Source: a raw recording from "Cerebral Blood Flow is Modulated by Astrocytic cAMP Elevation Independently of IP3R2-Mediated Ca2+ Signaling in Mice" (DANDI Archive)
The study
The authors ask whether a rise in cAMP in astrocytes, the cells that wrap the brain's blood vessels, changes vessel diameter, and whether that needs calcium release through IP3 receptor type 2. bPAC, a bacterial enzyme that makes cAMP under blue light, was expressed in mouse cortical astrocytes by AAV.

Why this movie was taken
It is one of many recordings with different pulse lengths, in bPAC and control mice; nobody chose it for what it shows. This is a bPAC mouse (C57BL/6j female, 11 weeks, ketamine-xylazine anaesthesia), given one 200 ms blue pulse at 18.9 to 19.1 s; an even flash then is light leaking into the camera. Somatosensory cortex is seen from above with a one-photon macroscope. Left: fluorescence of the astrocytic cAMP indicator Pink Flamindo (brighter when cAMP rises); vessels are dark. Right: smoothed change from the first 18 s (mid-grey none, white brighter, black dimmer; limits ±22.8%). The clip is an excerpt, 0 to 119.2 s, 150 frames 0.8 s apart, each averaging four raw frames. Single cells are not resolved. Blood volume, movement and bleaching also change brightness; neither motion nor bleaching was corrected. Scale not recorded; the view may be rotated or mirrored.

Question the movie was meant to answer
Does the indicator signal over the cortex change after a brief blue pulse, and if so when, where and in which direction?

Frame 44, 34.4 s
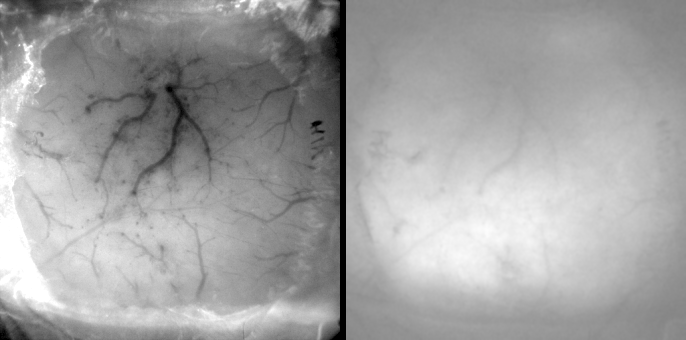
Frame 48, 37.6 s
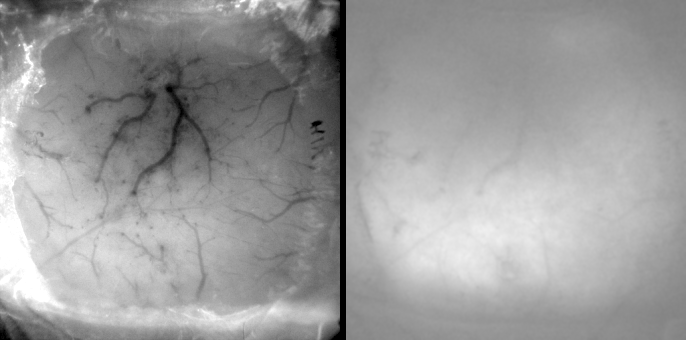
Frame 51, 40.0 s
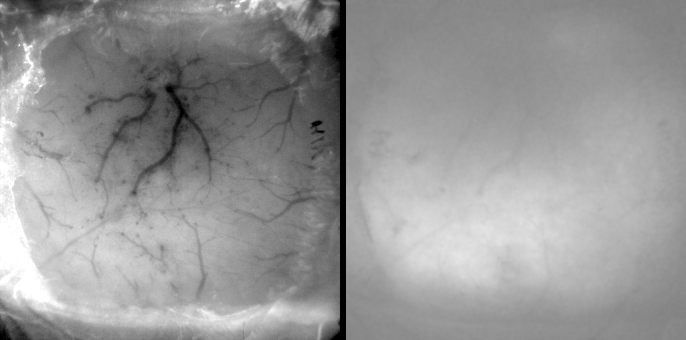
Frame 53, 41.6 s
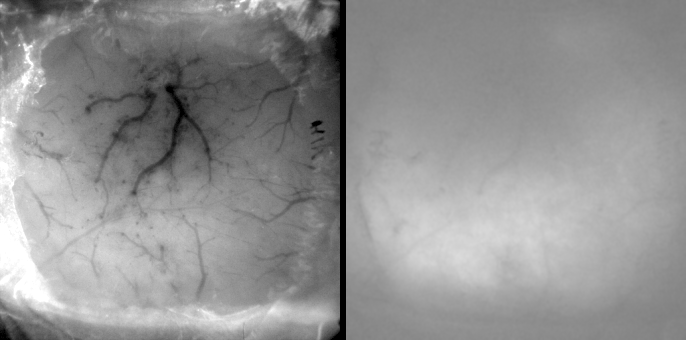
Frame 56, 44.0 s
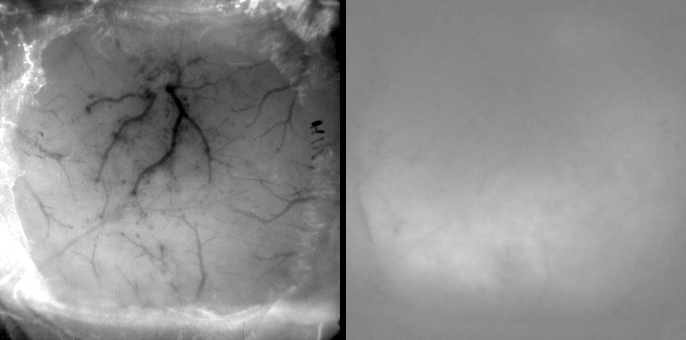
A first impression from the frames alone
The far cortex falls later, and the delay may be a logarithmic readout of bPAC drive. Frames: the two regions peak together at about 24.8 s (notes). The trunk region then reaches half its peak at about 38 to 39 s and the far cortex at about 43 to 45 s, and the far fall steepens until about 41 s. Another recording of this mouse (notes): a pulse five times longer raised the far peak by only a tenth but delayed its half-decay by about 20 s. Inference: if the indicator is near its ceiling and cAMP decays roughly exponentially late on, extra drive appears mainly as delay, equal to the decay time constant times the log of the fold increase. Twenty seconds divided by ln 5 gives about 12 s, close to the roughly 10 s bPAC dark lifetime in oocytes. On that reading, peak height understates regional differences and decay time may rank astrocyte cAMP better. This assumes bPAC activation scales with pulse length and that in vivo lifetime resembles that in oocytes.

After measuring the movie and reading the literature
Longer light stretches, not shifts, astrocyte cAMP signal
In one mouse and one pair of recordings, a five-times-longer blue light pulse made the astrocyte cAMP signal fade about twice as slowly overall instead of fading at the same speed after a fixed delay, so the proposed simple 'logarithmic clock' does not fit, though why fading slows is untested.

What could not be tested comes first: there is one pair of pulse lengths in one mouse, in unknown order, with no drug data. Any cause for a changed decay is therefore inference.

The reader saw something real. After a 200 ms pulse, cortex around the venous trunk and the far, lower cortex peak together at 24.8 s (15% and 19%), but reach half their peak at 39.6 and 43.8 s. Noise is below 0.1%. The lower field falls later in 4 of 4 bPAC movies from three mice; 2 of 2 controls return to baseline once the light ends.

The trunk is probably not the main factor. Decay time follows image row (rho 0.86) more than distance from dark vessel (0.54; 0.39 with row held constant), and the pattern sits at similar camera coordinates in different mice (rho 0.85). It resembles blue-light leak maps from control mice (0.63-0.88). I infer uneven light, uneven virus expression or both. Peak height does understate it: the right edge peaks no higher than the trunk yet falls about 3.5-4 s later.

The proposed explanation makes a sharp prediction. With the indicator near its ceiling and one decay constant, a stronger pulse should give the same falling curve, later. In the one-second recording of this mouse, aligned to the pixel, the fall is instead stretched about 1.9-fold; the 75-to-25% fall time goes from about 12 s to 18-26 s. Stretch beats shift in 654 of 654 neighbouring tiles with height free, and in 536 of 654 when brightness is left unscaled; 118 go the other way. Averaging frames over 0.8 s cannot do this, single tiles show it, and baseline choice leaves it at 1.8-1.9. Mixing of depths in each pixel could. Twenty seconds divided by ln 5 is thus not a lifetime.

Against my own reading: between regions of this 200 ms recording a shift does fit better than a stretch. In the two other 200 ms mice a stretch fits better, so the logarithmic reading of regional drive holds in 1 of 3 mice.

Why decay slows is open: saturated phosphodiesterase, mixed cells or a changed state of the mouse. Kinetic fits did not decide. With dose fixed at fivefold, saturable breakdown beats linear breakdown; with dose free they nearly tie; none reproduces both fall widths.

That longer light gives longer cAMP signals is already in print for this enzyme and indicator in HeLa cells (PMC5544736) and for a bPAC variant in neurons (PMC8522238); duration reporting dose beyond saturation is a known principle (PMC2543107). The source paper could not be read. What is left is a one-pair in vivo case, worth several pulse lengths in random order.

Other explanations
1. One logarithmic delay with a common time constant. Against: the stretch result above. For: 118 of 654 tiles in the unscaled test; and between regions of one recording a shift fits better in the main 200 ms movie (trunk-level rows to far rows 0.010 against 0.018) and mostly in the 1 s movie (0.015 against 0.017). In the other two 200 ms mice a stretch fits better (0.017 against 0.020; 0.021 against 0.035). 10%.
2. Saturable cAMP breakdown: better than linear with dose fixed at 5x (rms 0.47 against 0.73 trunk; 0.94 against 1.26 far), but about equal to linear with dose free (0.48, 0.95), and none gives both fall widths. 20%.
3. State change between recordings (anaesthesia, temperature, earlier stimulation; order unknown): one pair, not excluded. 30%.
4. Cells or depths with different time constants averaged in each one-photon pixel: could produce a stretch; not testable here. 25%.
5. Blood volume and bleaching: control drift is 1-2%, too small for the 15-20% signal, but could reshape the tail. Minor.
6. Processing: 0.8 s averaging is far shorter than a 10 s change in fall time; regional averaging is not the cause because single 10 px tiles show it; the excerpt ends after both signals return close to baseline, and baseline choice changes the factor little. Contrast clipping excluded by masking. Optical depth averaging remains (rival 4).

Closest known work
Nearest: PMC5544736 (opened by passages), Pink Flamindo. HeLa cells with bPAC: 'peak amplitude and duration of responses were dependent on the duration of the blue light'. Same indicator, enzyme and dose-to-duration result; differs in cultured cells. Left as new: the in vivo astrocyte case, the regional gradient, and stretch rather than shift in one pair.
PMC8522238 (opened by passages), PACmn: longer pulses gave 'larger and longer lasting' cAMP-evoked currents in neurons; bPAC current decays with a half-time of 10 s after 50 ms. Same direction; different cells and readout.
PMC2543107 (opened by passages), dose-to-duration encoding and 'signaling beyond saturation': the general principle; yeast pathway, different mechanism.
From memory only, not opened: rod photoreceptor saturation time against log flash strength.

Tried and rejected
Distance to the vessel trunk as main variable: rho 0.32 with a poor 32-pixel mask, 0.54 with a better one, 0.39 after removing row; secondary, not zero. In the 1 s movie the mask had 5 pixels and is not usable.
A general claim that regions at one dose differ by a pure shift: holds in 1 of 3 mice at 200 ms, dropped.
Constant cAMP ratio between pulses under a common ceiling: the inferred ratio climbs with time for every ceiling tried, e.g. trunk from 3 to 21 between 24 and 52 s at 1.1x peak; late values rest on a near-zero denominator.
Leak map from the 1 s movie of the same mouse: contaminated by signal, partly negative, discarded.
Kinetic fits of a check: poorly optimised, and the printed dose ratio is meaningless in the fixed runs; replaced by a check (same caveat on the printed ratio). Neither proves a mechanism. Single-curve logistic fits did not run.

